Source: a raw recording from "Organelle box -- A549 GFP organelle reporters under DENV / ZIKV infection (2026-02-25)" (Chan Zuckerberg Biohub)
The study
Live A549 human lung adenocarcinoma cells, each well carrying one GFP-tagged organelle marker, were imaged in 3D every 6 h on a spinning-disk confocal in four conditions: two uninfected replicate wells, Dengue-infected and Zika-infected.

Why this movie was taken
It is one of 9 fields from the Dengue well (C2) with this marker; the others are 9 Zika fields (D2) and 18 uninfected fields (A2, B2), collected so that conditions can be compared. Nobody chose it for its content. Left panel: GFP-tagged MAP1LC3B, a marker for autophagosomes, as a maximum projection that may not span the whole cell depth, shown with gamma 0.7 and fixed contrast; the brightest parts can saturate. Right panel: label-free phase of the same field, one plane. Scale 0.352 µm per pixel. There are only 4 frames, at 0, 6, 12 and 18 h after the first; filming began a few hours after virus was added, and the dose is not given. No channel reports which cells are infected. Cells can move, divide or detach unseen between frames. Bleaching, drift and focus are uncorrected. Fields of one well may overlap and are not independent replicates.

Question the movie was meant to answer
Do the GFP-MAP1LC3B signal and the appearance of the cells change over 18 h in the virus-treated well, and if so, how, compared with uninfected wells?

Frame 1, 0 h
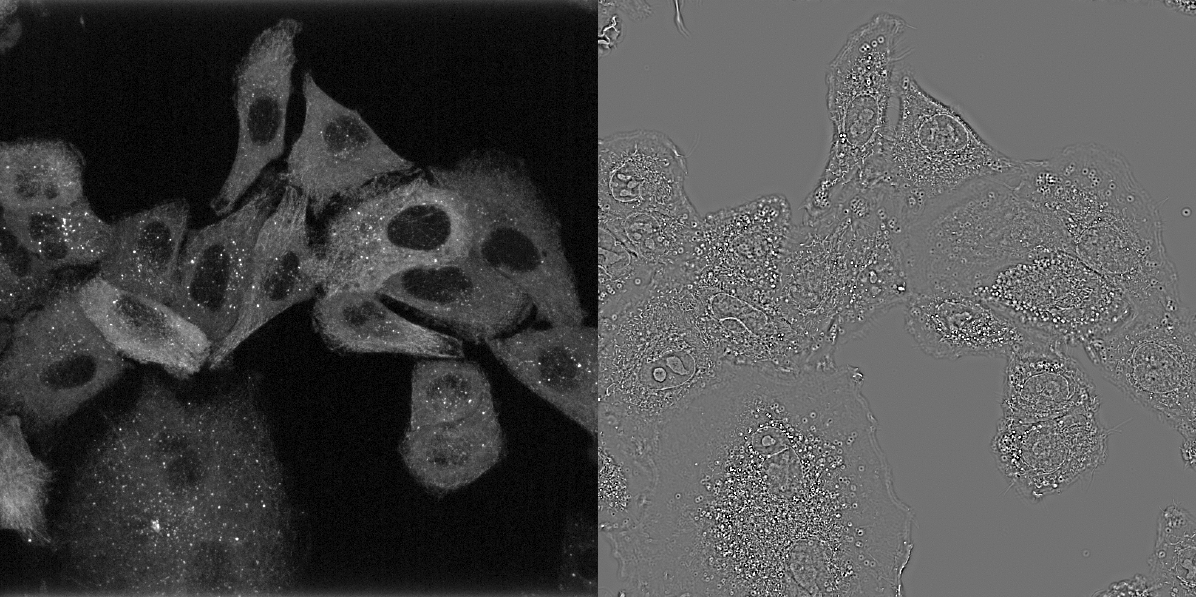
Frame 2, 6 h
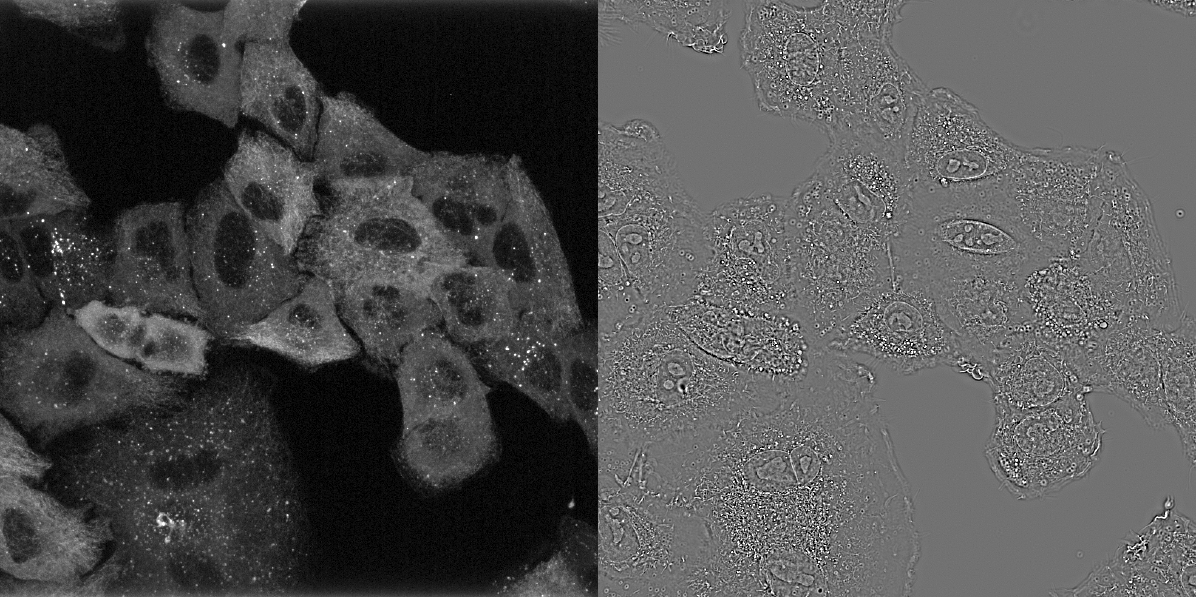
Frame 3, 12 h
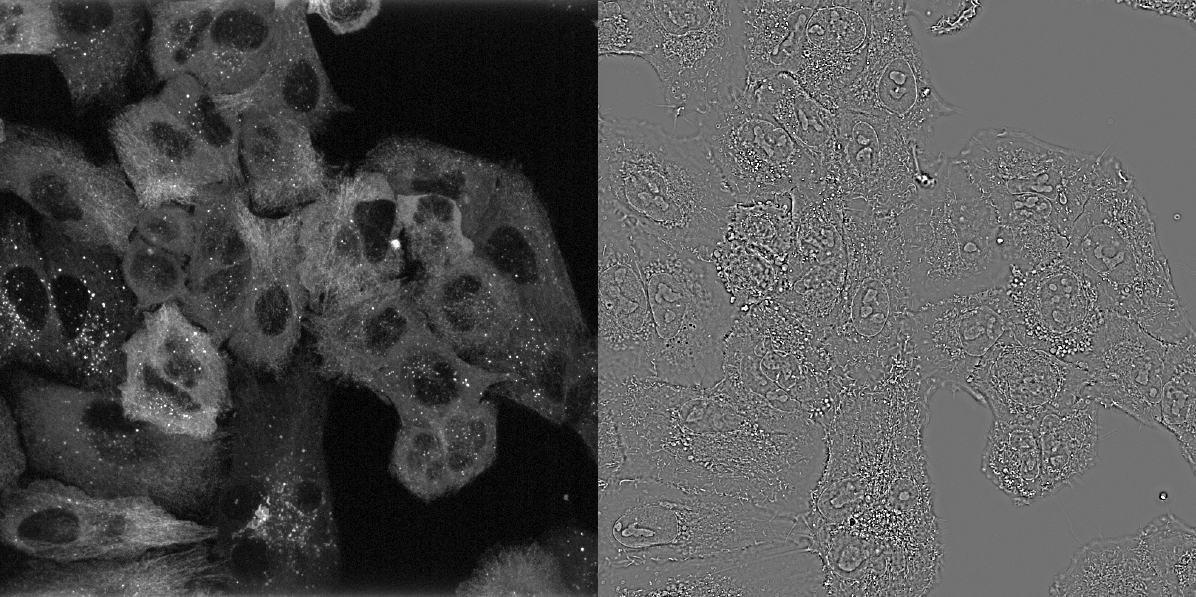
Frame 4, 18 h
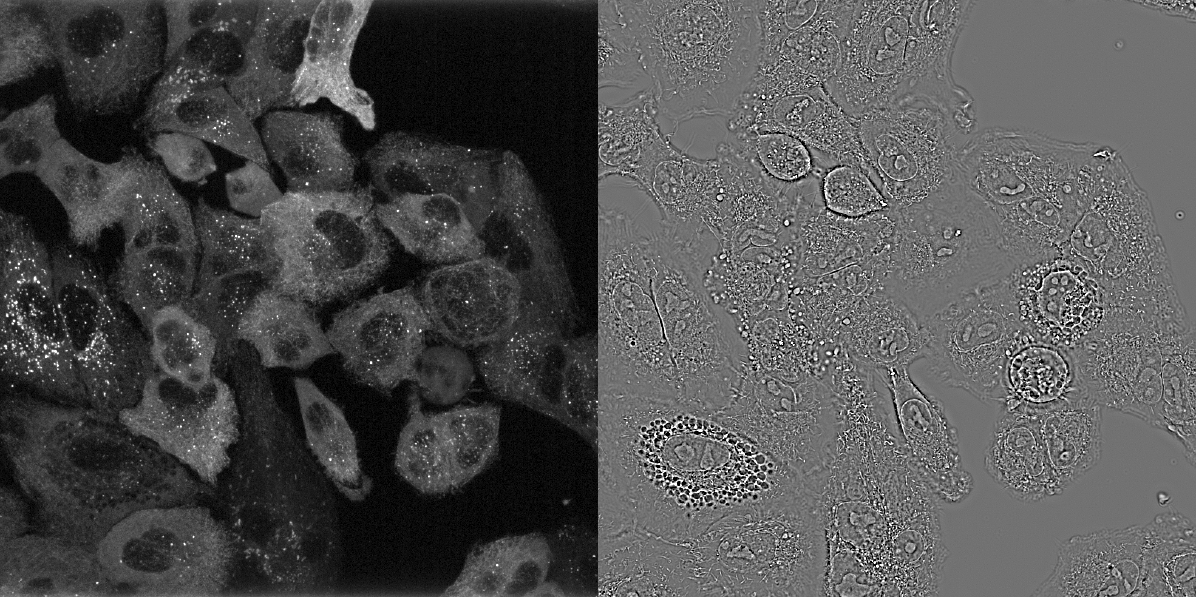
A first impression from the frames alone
Two neighbouring cells progressively move to large bright LC3B puncta over a depleted diffuse pool. Seen: the left-hand pair carries more and brighter puncta at each time point, crowded around dark nuclei, and its diffuse signal is lower than that of nearly all neighbours. Established knowledge: lipidated LC3 leaves the cytosol for membranes, and blocked clearance enlarges and accumulates puncta. GFP is usually quenched in acidic lysosomes, so persistently bright puncta lean toward unfused or poorly acidified compartments. Inference: a sustained flux imbalance is confined to two touching cells, either because they are sisters sharing a state or because something spread locally between them. Thinning of spread cells could explain part of the dim cytosol.

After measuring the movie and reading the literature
Two dengue-well cells accumulate bright LC3 dots
In a dengue-treated well, two touching cells hold more bright autophagy-marker dots at 18 hours than at the start, and cells rich in such dots take up more of three virus-well fields than of three uninfected fields, but nothing shows which cells are infected.

No channel marks infection, flux was not measured, and each virus has one well, so the cause of this behaviour cannot be tested here.

GFP-LC3 is partly spread through the cytosol and partly concentrated in dots on membranes. Two touching cells at the left edge of a dengue-well field were said to shift from the first state to the second. By eye, their shared border and nucleoli persist in all four phase frames. Their region is the densest in dots at 4 of 4 times, so it was already ahead at 0 h.

In the right cell, dots go from 30 to 69 and the punctate share from 0.15 to 0.28, almost all of that share by 6 h. In the left cell, dots go from 9 to 106 and the share from 0.06 to 0.36, but the frame edge crops it at 0 and 6 h. Comparison cells stay at 0.03-0.11, though 2 of 4 also roughly double. The right cell's dots per area and dot size are flat. Its diffuse signal falls from 615k to 481k by 6 h while dots gain 81k, so some transfer is possible then; later the diffuse signal is above its start. The left cell's diffuse signal rises at 18 h. Sustained depletion is not supported. Because the right cell doubles in area, a depth-limited projection may also have revealed more of its dots.

A scan of all cell area shows the behaviour is wider than the pair. Area with a punctate share above 0.15 reaches 6.1, 5.0 and 9.7% in 3 of 3 virus-well fields at 18 h, against 0, 0.4 and 2.4% in 3 uninfected fields. Whole-field share rises in 3 of 3 and falls in 3 of 3, and the difference remains at similar cell coverage. Against this, one uninfected field keeps a dot-rich region whose maximum rises from 0.19 to 0.24; DENV_6 comes into sharper focus; and most of the dengue rise comes from the pair and one edge cell.

By inference, uneven LC3 accumulation associated with the virus wells is the best reading (about 45%), with ordinary heterogeneity or well differences close behind (35%). Spread between the two cells rests on a single, cropped pair.

The record has no paper. Dengue is known to raise LC3 dots in fixed A549 cells (PMC8540618), and dengue and Zika raise GFP-LC3 dots in HeLa even without ATG5 (PMC6334974). My searches found no live single-cell equivalent. What remains new is small: when and how unevenly the dots build up. Staining for infection after filming, and the same scan across all 36 fields, would decide it.

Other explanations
1. Ordinary cell-to-cell heterogeneity or well differences (about 35%). For: the pair is the field maximum at 0 h; an uninfected touching pair starts at 0.18; an uninfected 0 h window has spot density 11.4 per 1,000 px, above the main pair's 6.0 at 0 h; 2 of 4 comparison cells in the main field rise too. Against: the hand-drawn uninfected pair falls to 0.13 and its spots per area halve (7.4 to 3.7), although the ROI-free scan finds the local maximum of that movie rising.

2. Flux block with cytosolic depletion, as first read (about 10%). For: R loses 134k diffuse and gains 81k punctate signal from 0 to 6 h. Against: later diffuse signal exceeds the start in R, and in L it rises with puncta. Flux was not measured.

3. Local spread between the two cells (about 3%). For: L appears to follow R. Against: L is cropped at 0-6 h, and only one pair was seen. Neighbour clustering was not tested.

4. Projection, focus or drift as the main cause (about 7%). A fixed-depth maximum projection could catch more puncta when cells flatten: R's area doubles and its spots per area stay flat, so part of its count rise could be this. Against for the pair: the sharpness index of the main field is the same at 0 and 18 h (2.13, 2.10), and R's fraction rises at every border setting. Uninfected2_3 also sharpens (1.62 to 1.89) while its field fraction falls.

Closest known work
Nearest opened: PMC8540618. DENV2 raises LC3-II and LC3 puncta in A549 against mock and heat-inactivated virus (MOI 10, 36 h). Same: virus, cell line, LC3, direction. Differs: fixed cells, viral proteins co-stained, no cell followed over time. Left as new: only the live 6-hourly view and how unevenly the dots are shared between cells.
PMC6334974 (opened): DENV and ZIKV induce GFP-LC3 puncta in HeLa at 24 h, with and without ATG5, so puncta need not be lipidated LC3 under infection. Same: both viruses, GFP-LC3. Differs: HeLa, fixed, transfected.
PMC5977252 (abstract only): ZIKV increases LC3 dots in HUVEC.
PMC4505648 (not in the open collection; title seen in the references of): dengue inhibition of autophagic flux, a lead for the flux-block idea.
PMC6625982 (abstract only): LC3-positive structures in autophagy-deficient cells, a caution on reading puncta as autophagosomes.

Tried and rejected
Larger or brighter puncta in R: not supported; median area 3 px throughout, contrast 206 to 178. L's apparent growth in spot area (2 to 3 px) is at the pixel limit and rests on 4 spots at 0 h.
Sustained loss of diffuse signal: not supported; a partial shift in R at 0-6 h remains possible.
Confined to the pair: rejected; puncta-rich regions occur in DENV_6, ZIKV_6 and uninfected2_3.
Crowding as the explanation of the field difference: weakened by coverage matching.
Focus: not excluded in DENV_6.
Neighbour clustering against chance: not run; cells and lineages cannot be segmented reliably at 6 h spacing.

